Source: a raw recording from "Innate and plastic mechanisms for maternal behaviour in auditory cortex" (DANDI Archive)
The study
Virgin female mice can learn to retrieve isolated pups while co-housed with a mother and litter. The authors imaged calcium in excitatory or inhibitory neurons of the auditory cortex of female mice during tones, recorded pup calls and calls morphed in tempo, to ask how much call sensitivity is innate and how much depends on experience and oxytocin.

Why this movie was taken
It is one of many recordings. Mouse NV103 (C57BL/6), a pup-naive virgin never co-housed, is a control for hearing calls under the microscope on three consecutive days; this is day 1. The file label appears to mean session 1, region 1, with calls j1a (non-prototypical), j6a and j6b (prototypical, having the most common inter-syllable interval). Sound times are not stored. One grey panel shows in vivo two-photon imaging of a calcium indicator (type not recorded) in excitatory neurons; brighter means more calcium, which rises with firing. The clip runs 0 to 58.11 s, from raw frames 897-1130 of 1220 at about 3.9 frames per second. A 7-frame (1.8 s) running mean and spatial smoothing blur brief events; fine flicker is photon noise. Motion and bleaching are uncorrected. Scale unknown; orientation may be rotated or mirrored.

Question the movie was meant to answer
Do excitatory neurons in this field change their calcium signal while pup calls are played to a naive female, and if so, which cells and when?

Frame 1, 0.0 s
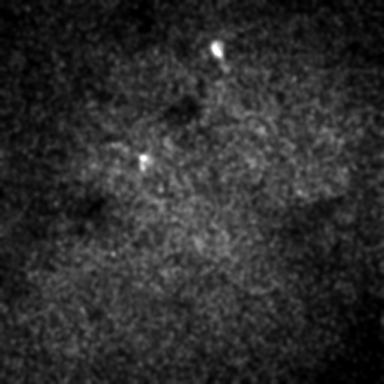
Excitatory neurons of the auditory cortex, lying in a felt of their own dendrites and axons, are being watched through a calcium indicator. Sound reaches them from the cochlea through the thalamus and from neighbouring cortical cells. When a neuron spikes, voltage-gated channels let calcium in and the indicator brightens within a fraction of a second, then fades over about a second or more as pumps clear it. Local inhibition usually keeps firing sparse. The experiment asks whether pup calls of common or uncommon rhythm already drive these cells in a virgin without pup experience.

At this moment most of the population is probably quiet: the neuropil glows dimly and unevenly, and few cell bodies rise above it. Two compact sources stand out. The brighter one appears to give off a short process, as a neuron would; the other, nearer the centre, has a small lobe beside it. Either could be firing, or could be a cell with high resting calcium, heavy indicator expression or autofluorescence; only a change over time will tell. The dark patches between them are probably blood vessels, which exclude the indicator and shadow the tissue beneath. With no sound times, nothing here can yet be tied to a call.

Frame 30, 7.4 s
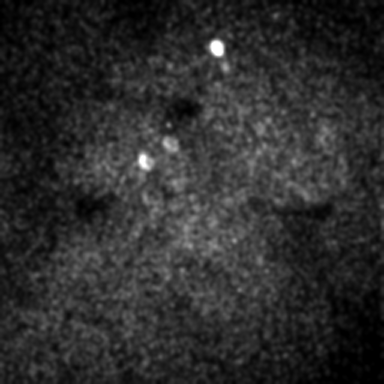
The excitatory neurons in view most likely gain calcium through firing, the upper and third cells most clearly. The third cell, beside the central bright one, is faint at first, climbs from about 1.3 s to a first crest near 4 s, and is a distinct round soma by 6.4-7.4 s. The upper neuron holds steady until about 5.5 s, then brightens by at least a quarter by 7.2 s, enough to saturate the display. That climb is about as long as the averaging window, so the calcium entry could have been quick. The central cell gains only slightly and looks rounder.

The vessel shadows and the texture of the neuropil keep their form over these seconds, to within photon noise, so no shift of the tissue is detectable. A depth change too small to reshape a vessel could still dim or brighten a soma and is not excluded. Because the cells peak together near 7 s, they may share an input, or something common to the whole animal such as arousal. The neuropil rises by only about 2%, so any population response is weak.

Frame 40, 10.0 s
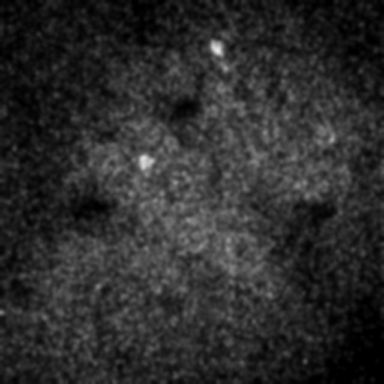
The excitatory neurons lose signal together, most likely because firing eases and calcium is pumped out. The third soma, beside the central bright one, fades first, mostly by 8.2 s, leaving a faint ring at 9.2-9.5 s. The upper neuron falls back by about a third between 7.4 and 9.2 s, and the central one loses the small gain it had made. A decline over one to two seconds suits indicator signal decaying after firing, slightly stretched by the averaging.

The ring shows that the third soma is still in the plane, with indicator in the cytoplasm around an unlabelled nucleus, which fits a cell that has quietened rather than left. The vessel shadows and neuropil texture still match their earlier form, so tissue drift is not needed to explain the loss, though a very small depth change cannot be ruled out. The neuropil returns to its starting level, having risen by only about 2%.

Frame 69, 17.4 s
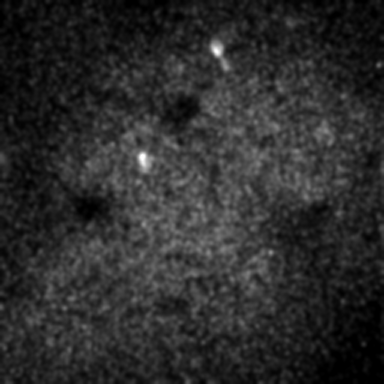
The upper neuron probably quietens and then fires again. Its soma fades to its weakest near 14.8 s, then recovers by 16.4-17.4 s and joins a process, probably a dendrite. The central neuron behaves differently: it looks like a weak crescent at 12.5 s, is compact again by 13.8 s, and then holds a nearly constant signal, so the two cells are not simply dimmed together. The third soma stays dim and is almost lost near 14.8 s, probably because its calcium is low.

A small tissue movement does occur at about 11.5-13 s, a sideways shift of roughly one-sixteenth of a soma width with a slightly poorer match of the whole image, and it may explain the crescent. The neuropil rises by about 3% in the same seconds, which could be the movement or weak activity shared across many processes. From 13.5 s onward the vessels and neuropil match their usual form about as well as before, so the upper neuron's dip and recovery are more likely calcium than a changing slice. A slight change of depth remains possible.

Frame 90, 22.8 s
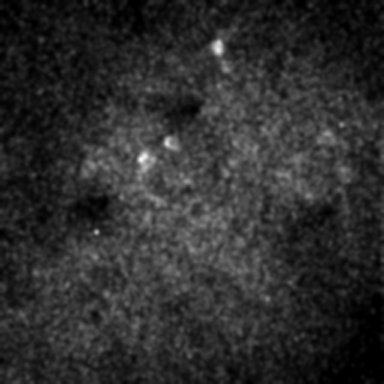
The third neuron, beside the central cell, probably fires again, and the upper neuron with it. The third soma is barely detectable at 18.4-19.2 s, visible by 20.0 s and clear at 21.0-22.8 s, brightest along one side, as expected where cytoplasm lies beside an unlabelled nucleus. The upper neuron brightens by about a third to a peak near 21 s, then falls back by 22.8 s, a decline of under two seconds that fits calcium clearance.

The central neuron keeps nearly the same signal while its neighbours change, although its outline looks patchier at 22.8 s. The vessel shadows and neuropil texture show no change beyond photon noise, so movement of the plane is not detectable here. A repeat of the paired rise seen near 7 s suggests that these two cells share an input or a common brain state. A climb over one to three seconds is slow for a single brief burst, even allowing for averaging, so repeated firing is likely. The neuropil rises by only 2-3% near 22-23 s, so a broad response is at most weak.

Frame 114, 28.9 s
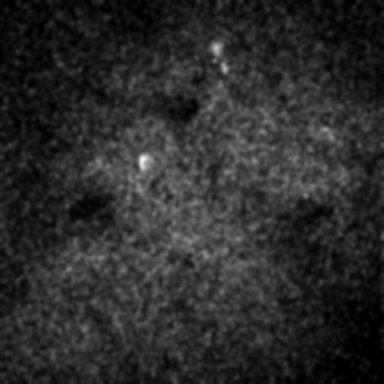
The third neuron, beside the central cell, loses its signal again, most likely as calcium is cleared after firing. Its soma is still bright on one side at 23.8 s, falls to a faint ring by 24.8 s, stays weak with a slight partial return at 27.9 s, and is nearly lost at 28.9 s. A fall over about a second suits calcium being pumped out, and the ring shows that the cell is still in the plane. The central neuron next to it stays bright throughout.

The upper soma holds a middling level until about 27 s and then dims to 28.9 s, so that a spot on its process, itself little changed, stands out. The image of the vessels and neuropil matches its usual form especially well at 28-30 s, which argues that this dimming is lower calcium rather than a slice moving from soma to dendrite. The neuropil dips by about 3% near 28.7 s, so there is no population response; if anything, activity eases across the field.

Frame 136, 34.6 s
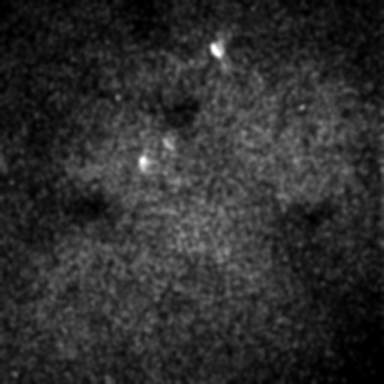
The upper neuron regains its somatic signal and holds it, most likely through sustained or repeated firing. Its soma brightens by more than half between 28.9 and 31 s and stays high to 34.6 s, whereas calcium from one brief burst should have been largely pumped out by then. The vessels and neuropil keep their usual form through most of this time, so a cell body settling back into the plane is the less likely reading.

The third neuron, beside the central cell, returns only partly: it is faint at 30.0 s, clearer along one side at 30.7-31.7 s, weak at 32.8 s, ring-like at 33.5 s and brighter again at 34.6 s. Its dip while the upper neuron stays bright and the central one hardly changes points to its own firing. The whole tissue begins a slight sideways drift only after about 34 s, which may contribute to the last of these changes. The neuropil stays at or a little below its usual level until then and starts to rise only after about 34 s.

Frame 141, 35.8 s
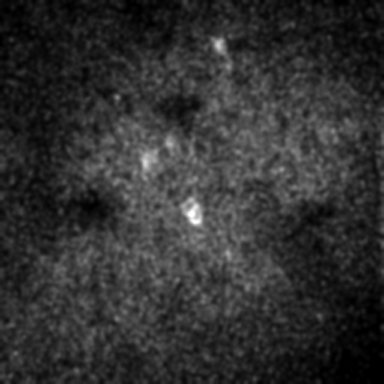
A fourth excitatory neuron, not seen before, has probably started to fire, at a moment when the whole tissue is also changing. Its place, beyond the central pair on the side away from the upper neuron, shows only a faint trace at 35.3 s. A ring appears there at 35.6 s, and by 35.8 s the cell is the brightest in the field. The bright rim and dim core fit a soma filling with calcium through voltage-gated channels while its nucleus excludes the indicator. The averaging would soften the onset, so the real rise was probably abrupt.

The neuropil also brightens across the field, by about 8% by 35.8 s, starting a little before the fourth cell. In other work such neuropil signals reflect the summed activity of many axons and dendrites [PMC5519560], so a broad rise in activity is possible. But the tissue slides sideways by about a fifth of a soma width in the same second, the upper soma dims and the central cell turns diffuse, so a new, brighter slice could raise the neuropil and expose this cell too. Persistence or decay will help decide.

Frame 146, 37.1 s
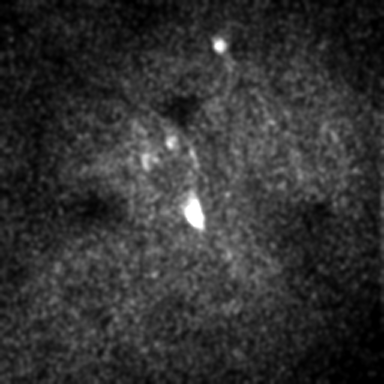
The fourth neuron goes on accumulating calcium, most likely from a strong burst or sustained firing. Its ringed soma at 35.8 s fills with signal by 36.4 s and stays the brightest cell through 37.1 s. The climb since 35.3 s is about as long as the averaging window, so the calcium entry could have been much faster. The display is now saturated, hiding any further rise, early decay or dark nucleus.

From 36.1 s a thin process shows beyond this soma, alongside the central pair, and by 36.6 s the cell tapers toward it. This is probably the apical dendrite of a pyramidal cell, lit by calcium entering with back-propagating spikes.

The neuropil brightens with it, by about 10% in nearly every part of the field, and the third neuron grows brighter than at any earlier time. Widespread activity, as with a sound, an arousal or a body twitch, would do this. In other work, twitches modulate a subset of auditory cortical neurons, and sounds can trigger them [PMC13326863]. The tissue is displaced by a fraction of a soma width at the same time, so part of the broad rise may be a different slice. No sound time is available to separate these.

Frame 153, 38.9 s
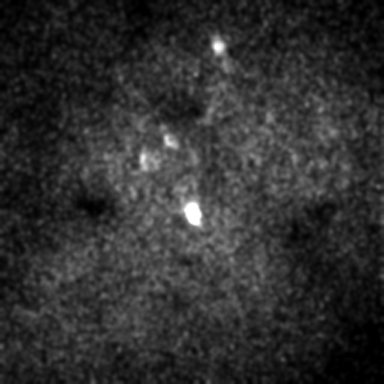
The fourth neuron still holds high calcium in its soma while its presumed dendrite loses about half its signal, consistent with firing that is easing or continuing more weakly. The process halves by 37.9 s and then stays faintly lit to 38.9 s, while the soma remains saturated, more than three seconds after it lit up. Thin dendrites clear calcium faster than somata because they have more membrane per volume. Saturation hides whether the soma itself has begun to decay.

Movement explains part of this, since the tissue is farthest from its usual position near 37.9 s and is already returning by 38.9 s. The dendrite-facing end of the soma becomes a dim, ring-like lobe at 37.4-37.9 s, then mostly drops out, leaving a compact body. The central cell becomes a ring at 37.9 s and brightens along one side by 38.9 s, while the third cell elongates and stays bright.

The neuropil is now falling back, from about 10% above its usual level at 37.1 s to about 7% at 38.9 s. It declines as the tissue returns, so spent activity and a restored slice are both possible.

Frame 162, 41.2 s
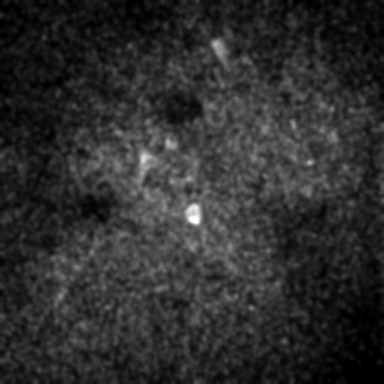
The fourth neuron is probably beginning to clear its calcium, about five seconds after it lit up. Its soma stays saturated through 39.9 s, then a dim core appears at 40.4 s and is plain by 41.2 s inside a still-bright rim, as expected if cytoplasmic signal falls enough to reveal a nucleus that excludes the indicator. So slow a decline suggests prolonged firing rather than one brief burst.

The upper and third neurons peak near 39.4 s and then dim together, as they have done before, which suggests that firing is easing in them too. By 39.5-40.5 s the neuropil and vessels match their usual form again, with the tissue only about one-tenth of a soma width out of place, yet the fourth cell is still intensely bright where nothing was seen earlier. This favours a real rise in its calcium over a newly exposed soma.

The slice is not quite the usual one at 41.2 s: the central neuron, beside the shrinking third cell, shows a tapering extension, probably a dendrite, and the nearer vessel shadow looks rounder. The neuropil has fallen to 3-4% above its usual level.

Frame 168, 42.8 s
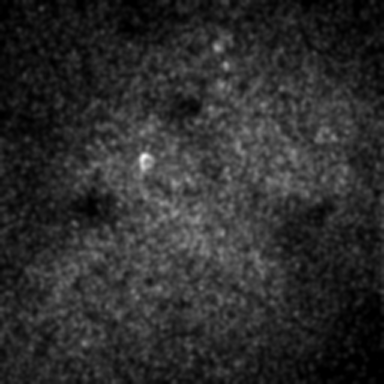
The fourth neuron disappears, through calcium clearance, a small change of slice, or both. Its soma is still bright at 41.7 s, clearly dimmer at 42.0 s, a faint patch at 42.2 s and merged with the neuropil by 42.8 s. That fall is about as long as the averaging window, so the true loss may have been faster still, which is abrupt for pumping after prolonged firing.

The central neuron exchanges its tapering dendrite for a bright-rimmed soma around a dim nucleus, and the nearer vessel shadow shrinks from its rounder outline, so the slice does change a little. Yet the sideways shift is only a small fraction of a soma width, and the neuropil and vessels match their usual form about as well as in quieter periods, so this was not a large tissue jump. The third neuron fades out and the upper one drops to the lowest level so far, leaving separate spots along its process. Low activity in all three cells together would also fit. The neuropil falls to about 2% above its usual level.

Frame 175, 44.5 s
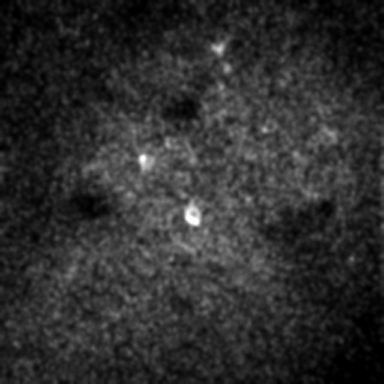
The fourth neuron returns, and a new burst of firing is at least as likely as its soma moving back into the plane. A faint patch at its earlier position at 43.3 s grows by 43.5 s into a bright ring around a dim nucleus at 44.0 s, then changes little to 44.5 s. Calcium entering with spikes could fill the cytoplasm this fast.

By 44-44.5 s the tissue lies within a small fraction of a soma width of its usual position, and the neuropil matches its usual form, yet this cell is bright where nothing showed during the first half-minute. That argues for raised calcium, whatever caused the brief loss. Small changes of slice still occur: the central neuron trades its ring for a spot at one end of a dimmer body, one flanking vessel looks wider, and thin neurites, probably dendrites, show near the faded third cell by 44.0 s. The upper neuron recovers only a dim wedge, so the fourth cell's return is not shared by all. The neuropil rises slightly, from about 2% to 4% above its usual level.

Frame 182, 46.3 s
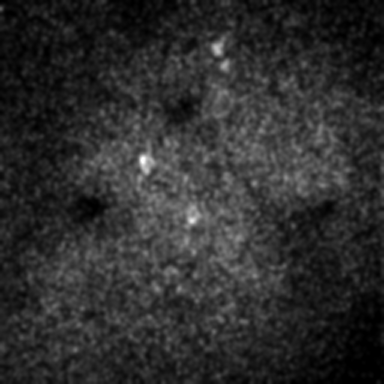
The fourth neuron loses most of its signal again, most likely as calcium is cleared after its second bright period. Its ringed soma is still bright at 45.1 s, clearly weaker at 45.6 s and a faint patch by 45.8 s, then changes little to 46.3 s. A fall over about a second is compatible with pumping; the plateau that follows could mean that weaker firing continues.

The vessels and neuropil match their usual form about as well as in quiet periods, so no large tissue shift accompanies the loss. The thin neurites near the third cell disappear over the same second and the central neuron looks longer and fuller, so a small change of slice may contribute. The upper neuron keeps a dim wedge and a separate spot on its process. The fourth cell's signal is still above the level at which it went unseen earlier, as expected if its calcium is only partly cleared. The neuropil stays within 2-3% of its usual level.

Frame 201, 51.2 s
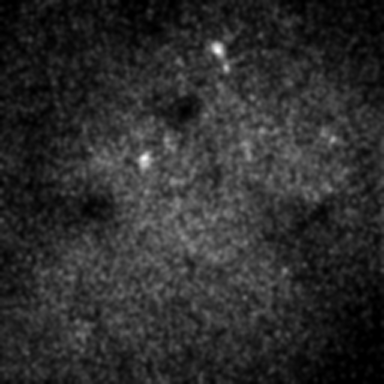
The fourth neuron finishes clearing its calcium, while the third neuron shows weakly again. The fourth cell's ringed soma, farthest from the upper neuron, narrows to a crescent by 47.1 s, is faint at 47.9 s and is almost lost from 48.6 s onward. A decline over about two seconds, with the vessels and neuropil holding their usual form, suits pumping after firing better than a slice sliding off the soma.

The third neuron, beside the steadily bright central one, is a small spot at first and opens into a ring by 49.7-50.4 s, fainter by 51.2 s, probably with little firing. A second ring on the flank beyond the vessel is probably a quiet soma that has been in the plane since the start, resolved now and then as photon noise allows. The upper soma recovers from its dim wedge to a rounder body by about 47-48 s and then holds steady.

The neuropil, about 3% up at 46.5-48 s, settles to its usual level afterwards, so no population response is evident.

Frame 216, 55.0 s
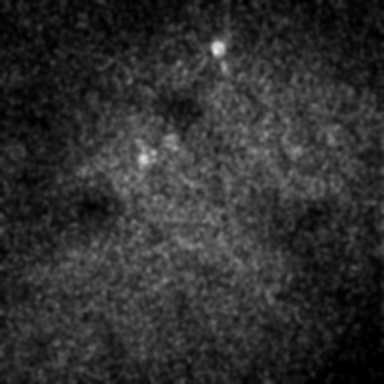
The upper neuron's soma and the spot on its process brighten together, most likely because spikes carry calcium into the dendrite. The spot is weak until 52.5 s, rivals the soma from 53.2 to 54.3 s, then fades to a faint streak by 55.0 s. The soma rises by about a third over the same seconds. The tissue stands still while they brighten: from 53 to 54.4 s the neuropil and vessels match their usual form as well as at almost any time, and the neuropil does not change. The spot has often varied independently of the soma, so a small neighbouring cell is also possible.

The third neuron, beside the vessel, strengthens from 53.2 s as well, repeating its habit of rising with the upper cell.

Movement returns only after about 54.5 s, when the image begins to slip and the neuropil starts to brighten. It probably explains much of the spot's final fading, the larger, rounder upper soma at 55.0 s, and the central neuron's breaking into dimmer patches. The nearby vessel shadow pales in the same second.

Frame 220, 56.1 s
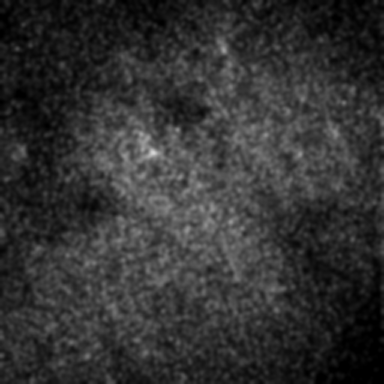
The upper neuron, one of the most dependable bright cells in this clip, is lost from view, most likely because the plane slides off its soma. Its cell body is round and bright at 55.0-55.3 s, dimmer at 55.6 s, patchy at 55.8 s and only a short streak by 56.1 s, probably its edge or a piece of dendrite. Calcium pumping could dim a soma over about a second, but would not shrink it to a streak, and the whole image is slipping sideways and losing its match to the usual plane.

Other neurons are resliced at the same time. The third cell, beside the vessel, fades, and the bright spot of the central one gives way to a triangular patch. Another faint ring, probably a quiet soma, and a thin straight neurite, probably a dendrite, emerge farther from the vessel by 56.1 s.

The neuropil brightens broadly, reaching about 15% above its usual level by 56.1 s. Because the vessel shadows fill in too, a new and brighter depth explains most of this, but a rise in activity that accompanies the animal's movement is not excluded.

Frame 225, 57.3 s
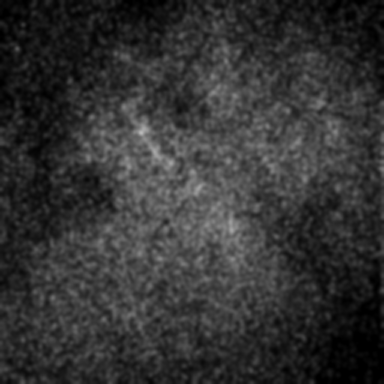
The imaged plane moves on past the neuronal cell bodies, and now cuts mainly through neurites. Beside the vessel, the triangular patch at 56.1-56.3 s stretches into a slanting process by 56.8 s, which by 57.3 s is longer and beaded, with one brighter swelling. This is probably a dendrite entering the plane lengthwise, perhaps belonging to the cell that supplied the patch. Calcium entering with back-propagating spikes could light a dendrite, but here its soma is not seen to brighten.

The rest of the tissue supports movement, now the largest of the clip: the image matches its usual form only poorly and appears displaced by half a soma width or more. The upper neuron's remaining streak fades by 56.8 s, the faint quiet soma is lost by 56.6 s, and the straight neurite farther away is reduced to a short segment. No bright soma remains, so this slice says little about who is firing.

The neuropil reaches its brightest, about 17-18% above its usual level, while the vessel shadows shrink and pale. A different depth explains filled-in vessels, which calcium cannot, so the rise is not good evidence of a call response.

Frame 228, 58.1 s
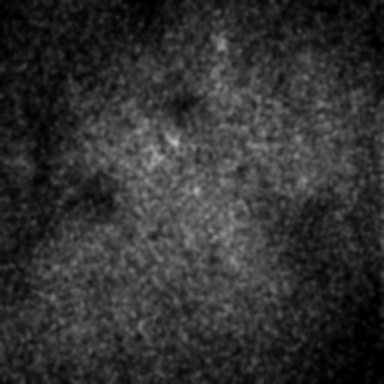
The excitatory neurons give no clear sign of firing as the clip ends; the plane most likely begins to return toward its usual position. The slanting dendrite beside the vessel breaks up by 57.6 s, leaving two faint patches, while a short bright segment appears between it and the vessel and strengthens to 58.1 s. It lies about where the third neuron should reappear, and a small bright spot returns near the upper neuron's place, so both may be soma edges coming back into the plane. Local calcium entry could also light them.

The vessel shadow darkens again, the straight neurite's last piece fades by 57.9 s, and the image recovers part of its match to the usual plane, all as expected of returning tissue. The neuropil falls from about 18% to 13% above its usual level.

Over the whole clip, the fourth neuron near 35.8 s is the best candidate for strong firing, and the upper and third neurons probably fired repeatedly while the tissue was still. The neuropil rose broadly near 36 s and after 55 s, each time with movement. Without sound times, call responses are neither shown nor excluded.

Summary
Excitatory neurons of the auditory cortex receive sound-driven input from the thalamus and from cortical neighbours. When they spike, calcium enters and brightens the indicator, then is pumped out. Local inhibition usually keeps such firing sparse.

For the first 34 s the tissue was nearly still: the vessels and neuropil varied no more than photon noise. The upper neuron (peaks near 7, 21 and 31-34 s) and the third neuron (near 4-7 and 21-23 s) rose and fell, often together, so their calcium probably changed. The central neuron stayed bright with little change.

Near 35 s the tissue shifted by about a fifth of a soma width, the neuropil brightened by about 10% across the field, and a fourth neuron lit up with a presumed dendrite. It stayed intense to 40 s, when the tissue was almost back in place, vanished by 42.8 s, returned at 44 s and faded by 48.6 s. At 53-54 s the upper soma and its process brightened together in still tissue. After 55 s a larger shift carried the somata out of the plane, and the neuropil brightened by 17-18% as vessel shadows filled in.

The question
Calcium probably did change in some excitatory neurons, but no change can be tied to a call. The upper and third neurons changed repeatedly with no detectable tissue movement; a very small change of depth is not excluded. The fourth neuron was unseen at 0.0-34 s, rose at 35.3-35.8 s, peaked near 37 s, and was bright again at 44.5 s. Movement coincided with its onset, yet it was bright at 39.5-40.5 and 44-45 s, when the surroundings looked as usual, so a genuine rise is likely. The neuropil rose broadly at 34.5-39 s; this may be population activity, a changed slice, or both. The larger rise after 55 s is mostly movement. Elsewhere the neuropil stayed within about 4% of its usual level. Without sound times, call responses are neither shown nor excluded.

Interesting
1. The upper and third neurons rose and fell together before 34 s (correlation about 0.7), while the central cell between them in brightness hardly varied. Shared input, a common state such as arousal, or a very slight depth change could explain this. Confidence in the correlation is high, in its cause moderate. Imaging with a calcium-independent structural label would separate the two.

2. A broad neuropil rise, a small tissue shift and the fourth neuron's onset all came within about a second near 35 s. The mouse may have twitched or become aroused, perhaps after a sound. In other work, brief twitches modulate some auditory cortical neurons, and sounds can trigger them [PMC13326863]. Movement of the tissue is very likely; a behavioural cause is a guess. Video of the face and body, pupil tracking and logged sound times, with silent control trials, would test it.

3. The fourth neuron's presumed dendrite lost about half its signal by 37.9 s while its soma stayed saturated. This could reflect faster clearance in thin processes, but the tissue was then farthest from its usual position, so the dendrite may have partly left the plane. Confidence is low. Fast volumetric imaging would test it.

